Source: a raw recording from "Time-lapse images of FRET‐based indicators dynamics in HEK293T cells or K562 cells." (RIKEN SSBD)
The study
Clustered protocadherins are cell-surface adhesion proteins involved in neuronal self-recognition. Two separately transfected human HEK293T populations were mixed and imaged live 24 h later. Here one expresses mouse γB2γA3 chimera (γB2 with EC2-EC3 from γA3) with the donor mTurquoise2 in EC1; the other expresses γB2 with the acceptor Venus in EC5. Both lack the intracellular domain and have optimized linkers.

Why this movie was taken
It is one of many close-ups of single donor-acceptor contacts, collected to compare original with optimized linkers and matched with mismatched protocadherin pairs; this is a mismatched pair. Confocal, 60x, one plane. Two panels show the same 27.6 x 7.2 µm field: top, cyan, donor (405 nm excitation); bottom, yellow, acceptor excited directly at 515 nm, so not a FRET channel. 60 frames, about 1.03 s apart, 0 to 60.9 s. Between frames 10 (9.2 s) and 11 (10.3 s) a full-power 515 nm pulse was aimed at an undrawn circle 2.8 µm wide, centred about 41% from the left and 33% from the top of each panel, to bleach Venus. Lightly smoothed, enlarged 3x (0.046 µm per pixel), fixed contrast per channel, no drift or fading correction; brightest donor pixels saturate. Temperature unknown.

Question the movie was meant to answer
Does donor brightness in the targeted spot change after the acceptor is bleached, as it would if FRET were occurring there, or not?

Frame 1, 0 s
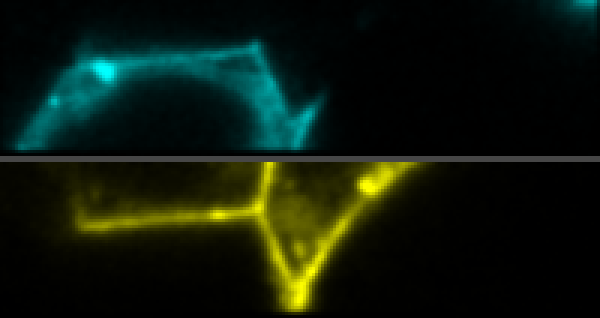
Two populations of HEK293T cells press against each other, one carrying the γB2γA3 chimera with mTurquoise2 in EC1, the other γB2 with Venus in EC5. In other work, matched protocadherins bind across the cell gap antiparallel through EC1-EC4, with EC2-EC3 conferring much of the specificity. That pairing should bring one molecule's EC1 near its partner's EC5, close enough for FRET. Here the EC2-EC3 domains are mismatched, so trans binding should be weak or absent. Destroying Venus removes the acceptor, and any donor that had been passing energy to it should brighten.

The donor cell's membrane and a cytoplasmic band, probably partly endoplasmic reticulum, surround a dark interior that is probably the nucleus. Venus outlines what look like two acceptor cells, sharing a border that meets the donor cell's corner; one wedges down its side, and a thin donor process follows the wedge's far flank. The target covers this corner. The donor and Venus membranes match along the contact, so the cells are apposed within optical resolution, which is far coarser than FRET range. Neither protein is clearly concentrated there: Venus is as bright on borders without visible donor. Bright puncta are probably clusters or vesicles. This is the unbleached baseline; binding remains untested.

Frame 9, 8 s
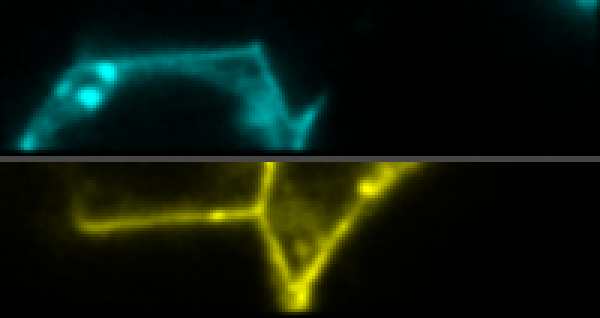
The donor cell is moving bright mTurquoise2 compartments about while its contact with the Venus cells holds still, still before bleaching. On the side of the nucleus away from the target, a new punctum appears beside the perinuclear band at about 3 s and grows large and bright by 8 s, while the older punctum next to it stays put. Smaller ones shift or brighten along that flank. Seconds are too short for new protein synthesis, so these are probably vesicles or endosomes carrying the chimera into the focal plane, though local fusion could contribute. None has a matching Venus spot, which suggests they belong to the donor cell's own traffic.

At the targeted corner, the membranes keep their shape and alignment, and the Venus punctum on the contact at the target's rim does not move, as expected for a settled junction. Vesicle traffic can therefore change donor brightness without any acceptor loss, so only a change at the contact itself, timed to the pulse, would suggest FRET.

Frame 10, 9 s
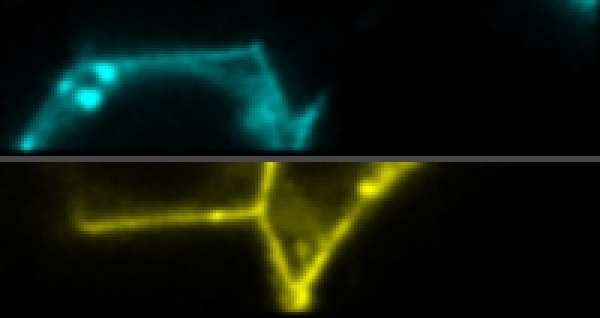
The junction stays settled through this last second before the pulse, so this frame is the reference for the FRET test. At the targeted corner, the donor cell's membrane and the Venus-bearing borders keep their shape, alignment and roughly their brightness, with no sign that either protocadherin is gathering at the contact or leaving it. Stable apposition does not show that the mismatched molecules bind, because other adhesion proteins could hold these cells together.

On the far flank of the donor cell, the two large mTurquoise2 compartments stay in place. The small one nearer the plasma membrane looks slightly brighter and shifts by perhaps 0.2 µm, which would fit a vesicle jiggling or drifting through the focal plane, but one frame cannot separate that from flicker. The large compartments saturate, so any further gain or loss of chimera in them would be hidden.

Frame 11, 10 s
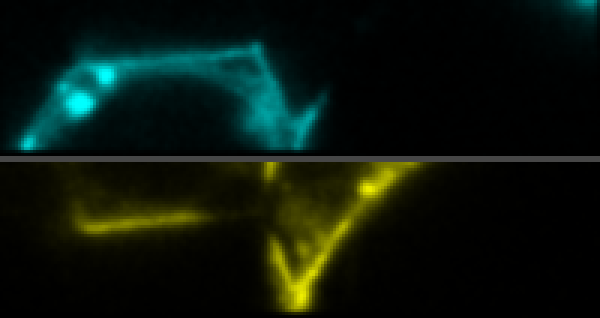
The pulse has destroyed about seven eighths of the Venus fluorescence at the corner where the two acceptor cells meet the donor cell, so most nearby chimeras have lost any potential energy acceptor. The γB2 protein should still be there, since bleaching silences the fluorophore without removing the adhesion molecule. The Venus borders on all three arms have gone dark near the junction but survive farther out, so γB2 diffusing along the membrane has not visibly refilled the gap within this interval. The contact punctum at the target's rim has also gone, so the bleach extends to the circle's edge and a little beyond.

The chimera's mTurquoise2 does not brighten along the bleached contact: it changes by only about 1%, within its 2% frame-to-frame scatter. That argues against strong FRET, as expected for mismatched EC2-EC3 domains, but does not exclude weak or rare binding. Slight changes in the cytoplasmic band beneath look like internal rearrangement. On the unbleached far flank, one large donor compartment shifts about 0.5 µm, probably ongoing vesicle traffic.

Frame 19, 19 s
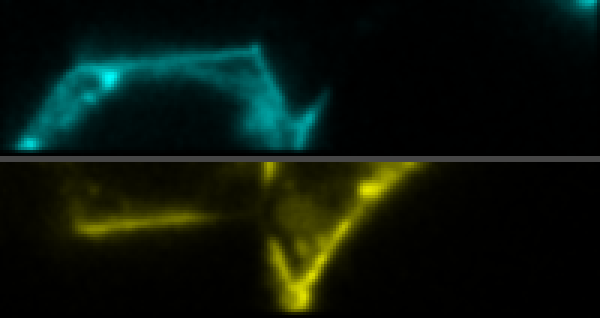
The acceptor-depleted corner stays nearly empty of fluorescent γB2 for nine seconds, and the chimera's mTurquoise2 there still shows no clear rise, so this longer view supports the earlier reading: no strong FRET at this mismatched contact. Venus creeps back only faintly at the edge of the bleached acceptor border. Unbleached γB2 is therefore probably diffusing in slowly, perhaps slowed by crowding or neighbouring interactions in the membrane; this alone does not reveal trans binding. Because recovery is so small, the donor comparison is still made with few acceptors present.

The large donor compartment that appeared before the pulse collapses mainly between 11 and 14 s, leaving a small, changing spot, while its neighbour persists. That rules out general fading, and the site lies well outside the target, so acceptor loss there cannot explain it. A vesicle leaving the focal plane is most likely; fission or fusion remains possible.

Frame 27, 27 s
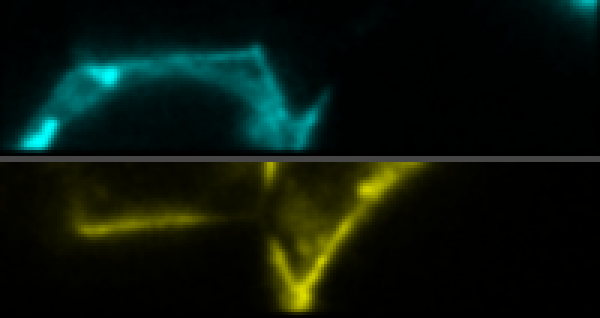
The donor cell keeps moving chimera-rich compartments along its far flank while the bleached corner barely changes. Low on that flank, where the cell leaves the field, an mTurquoise2 compartment brightens abruptly between 20 and 22 s, then enlarges, rounds up and is elongated again by 27 s. Vesicles or a tubular endosome probably moved in from outside the field or focal plane; fusion is possible, but saturation hides how much chimera was gained. The long-lived compartment nearer the contact spreads toward the plasma membrane, while the small spot left by the earlier collapse flickers in and out and is gone by 26 s, which favours movement through the focal plane.

At the corner, Venus recovers little, so unbleached γB2 is still slow to refill the membrane. The chimera there shows no sustained rise. Because the large donor gains lie far from the target and begin over ten seconds after the pulse, they reflect traffic, not lost FRET.

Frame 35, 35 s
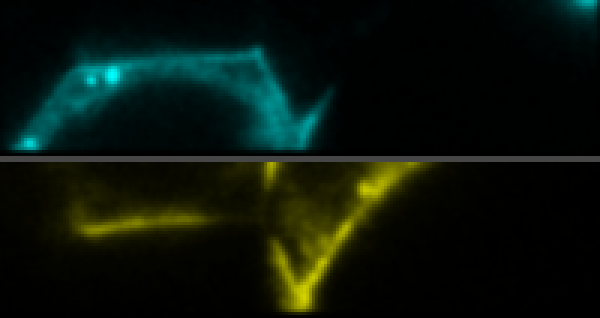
The donor cell splits up its chimera-rich compartments on the far flank, while the bleached corner stays the same. The elongated mTurquoise2 compartment low on that flank narrows, then separates between 28 and 30 s. One part stays at the field edge; the other rounds up, moves about 1 µm along the cytoplasmic band between 31 and 34 s, and fades to a trace. This looks like fission of a tubular endosome with one carrier moving off, perhaps along a microtubule, although two touching vesicles parting would look similar. The fading probably means it left the focal plane. The upper compartment, which had spread toward the plasma membrane, also resolves into two round puncta by 32 s, so it too divided or was a cluster all along.

At the corner, γB2-Venus still barely refills the gap about 25 s after the pulse, and the chimera along the contact shows no delayed rise. This further supports the absence of strong FRET.

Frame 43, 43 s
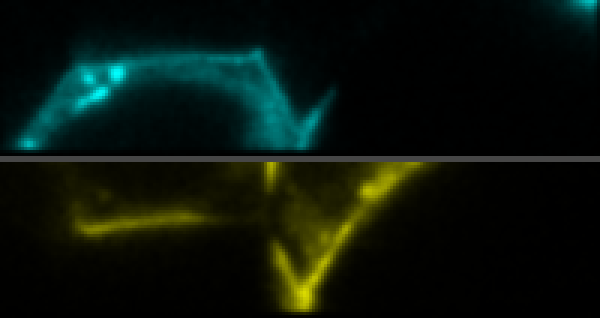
The donor cell brings another chimera-rich compartment into view on its far flank. A bright mTurquoise2 spot appears at 41 s on the nuclear side of the two round puncta, moves about 1 µm toward them within the next second, then becomes a tubule about 1.5 µm long by 43 s. A membrane carrier probably entered the focal plane and ran along the nuclear side at a microtubule-motor pace, stretching as it went; a tilt that revealed its length is also possible. New synthesis could not supply it this fast. The two older puncta remain distinct, so they are probably separate compartments by now.

Inside the acceptor cell across this contact, a faint Venus spot that had dimmed returns at 36 s, where it was already visible before the pulse. It lies about 1.5 µm beyond the contact and matches no donor compartment, so it is probably that cell's own γB2 vesicle, wavering in and out of focus, rather than material passed between cells.

At the bleached corner, γB2-Venus remains largely depleted about 33 s after the pulse. The chimera along that contact brightens by several percent from about 42 s, with a tiny mTurquoise2 spot close to the membrane, so a carrier passing beneath is the likelier source. Beginning some 30 s after the pulse, neither this nor the far-flank gain is FRET release.

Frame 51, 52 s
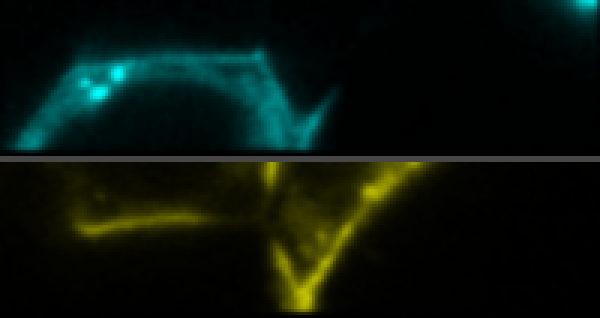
The donor cell brings two chimera-rich compartments together on its far flank, then parts them. By 44 s the new tubule joins end to end with the larger of the two round puncta, and the pair draws into one compact body by 47 s. It then stretches, shows two lobes at about 49.5 s, looks like a single elongated body a second later, and separates into two spots by 52 s. Repeated near-parting and rejoining fits docking and sliding past each other at least as well as transient fusion followed by fission. Saturation hides whether chimera was exchanged, and contact below the resolution limit would look the same. The smaller punctum stays distinguishable, although one lobe nearly touches it. Lower on that flank, the compartment at the field edge dims and spreads by 50 s, probably because it left the focal plane.

At the bleached corner, γB2-Venus is still largely missing about 42 s after the pulse, so few fluorescent molecules have entered from the surviving borders. The small rise in the chimera's mTurquoise2 along the contact fades by about 46 s, so it was not sustained, leaving the case against strong FRET unchanged.

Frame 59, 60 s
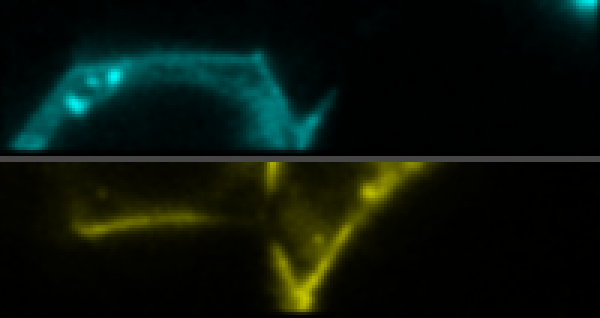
The donor cell keeps shuttling chimera-rich compartments to the end, while the contact gives no FRET-like response. One of the two spots that had just parted, the one on the nuclear side, swells at 53 s and is reduced to haze by 55 s, probably by leaving the focal plane. At 57 s a bright mTurquoise2 spot appears low on that flank and moves slightly toward the field edge; by 59 s it is gone, and another sits about 2.6 µm further up. Two compartments crossing the plane are more likely than one carrier, because haze already marked the upper site while the lower spot was still bright, and a single carrier would have had to reverse and cover that distance in one second. The other two puncta shift only slightly.

About 50 s after the pulse, γB2-Venus still leaves a clear gap at the corner, so exchange along the membrane is slow or much of the protein is immobile. The chimera there never shows a sustained rise; it fades to a similar extent to the unbleached stretch of the same contact. This is consistent with mismatched EC2-EC3 domains failing to pair. A small rise hidden by fading or noise remains possible, and this movie has no matched control.

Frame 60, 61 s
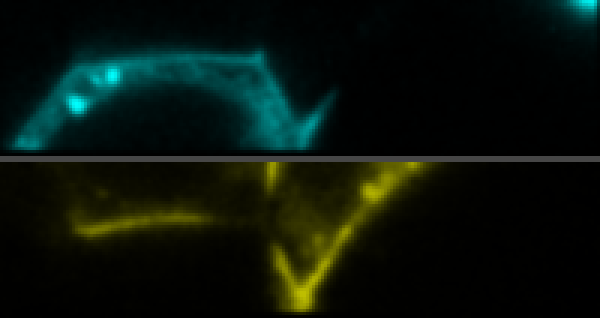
The donor cell and its contact barely change in this last second, so the movie ends with vesicle traffic continuing and no FRET-like response. On the far flank, the smallest mTurquoise2 punctum keeps its peak brightness and steps about 0.25 µm toward its bright neighbour. It has moved back and forth by similar amounts over the last few seconds, so this is probably vesicle jitter or movement through the focal plane, and it does not show that they are docking or fusing. The lower compartment looks rounder but stays put. The faint Venus vesicle in the acceptor cell opposite also persists, still without a donor match.

At the corner, γB2-Venus remains depleted about 51 s after the pulse, while the chimera along the contact shows no rise. The cells thus stay apposed without detectable energy transfer, as expected if mismatched EC2-EC3 domains do not pair in trans. The movie cannot rule out weak binding, and other adhesion proteins probably hold the contact together.

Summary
Matched protocadherins bind antiparallel across the cell gap through EC1-EC4 in other work, with EC2-EC3 conferring much of the specificity (PMC5106212). Here the γB2γA3 chimera, carrying mTurquoise2, faces γB2-Venus with mismatched EC2-EC3, so the donor should have no bound acceptor to lose energy to. From 0 to 9 s the donor cell and two acceptor cells stayed apposed at a settled corner, with neither protein clearly enriched there. The pulse removed about seven eighths of the corner Venus by 10 s. The chimera along that contact changed by only about 1%, with no sustained rise later, and Venus had barely refilled the gap by 61 s. Meanwhile, the donor cell moved chimera-rich compartments, probably vesicles or endosomes, along its far flank. One grew by 8 s and collapsed at 11 to 14 s; a tubule split at 28 to 30 s; others joined and parted at 44 to 52 s. The contact persisted throughout, probably held by other adhesion proteins.

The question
No sustained increase in donor brightness appears at the bleached contact, so I see no sign of FRET there. The comparison from 9 to 10 s is the most direct: Venus vanishes while mTurquoise2 stays within its 2% frame-to-frame scatter. In companion movies of matched pairs the same kind of measurement jumps at the pulse, by about 45% at two γB2-γB2 contacts and 25% at a chimera-chimera contact, so the test can detect binding and this contact lacks a response of that size. Of two other mismatched contacts, one shows no rise and the other a brief, uncertain one. Later, the chimera at the target fades to a similar extent to the unbleached contact (about 14% and 17% by 61 s). A rise of several percent at 42 to 45 s comes over 30 s after the pulse, with a tiny donor spot nearby, so it probably reflects traffic. A response of a few percent could still be hidden by noise, fading or the corner's slow 0.3 µm shift, so weak binding is not excluded.

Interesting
1. γB2 barely refills the gap in 51 s, although a membrane protein diffusing at 0.1 µm²/s would typically travel about 3 µm. Recovery is just as small in the matched companion movies, so the presence or absence of trans pairing does not by itself explain the slowness. Cis assemblies, crowding or trapping could. I am confident of the weak recovery, less so of the cause. Quantitative FRAP of cis-interaction mutants, on free and contacting membrane, would test this.

2. Bright donor puncta are mobile and frequent, while Venus bodies inside the acceptor cells are few, fainter and slower. Venus is more acid-sensitive than mTurquoise2, whose pKa is only 3.1 (PMC6508812), so acidic endosomes could hide γB2. But in other work endolysosomal targeting of γA3 needs a cytoplasmic motif (PMC4660814), and these constructs lack the intracellular domain, so some donor compartments may be secretory carriers instead. This is speculative, because expression may differ and these are different cells. Swapping the fluorophores, neutralising with bafilomycin and adding endosome and Golgi markers would test it.

3. A thin donor process stays beside the acceptor wedge's far flank throughout, despite the mismatch. I am fairly sure it persists, but unsure that it adheres. N-cadherin, which HEK293 cells express endogenously and concentrate at their contacts (PMC5936767), could hold it; z-stacks, N-cadherin knockout or calcium chelation would help, though chelation also disrupts protocadherins.

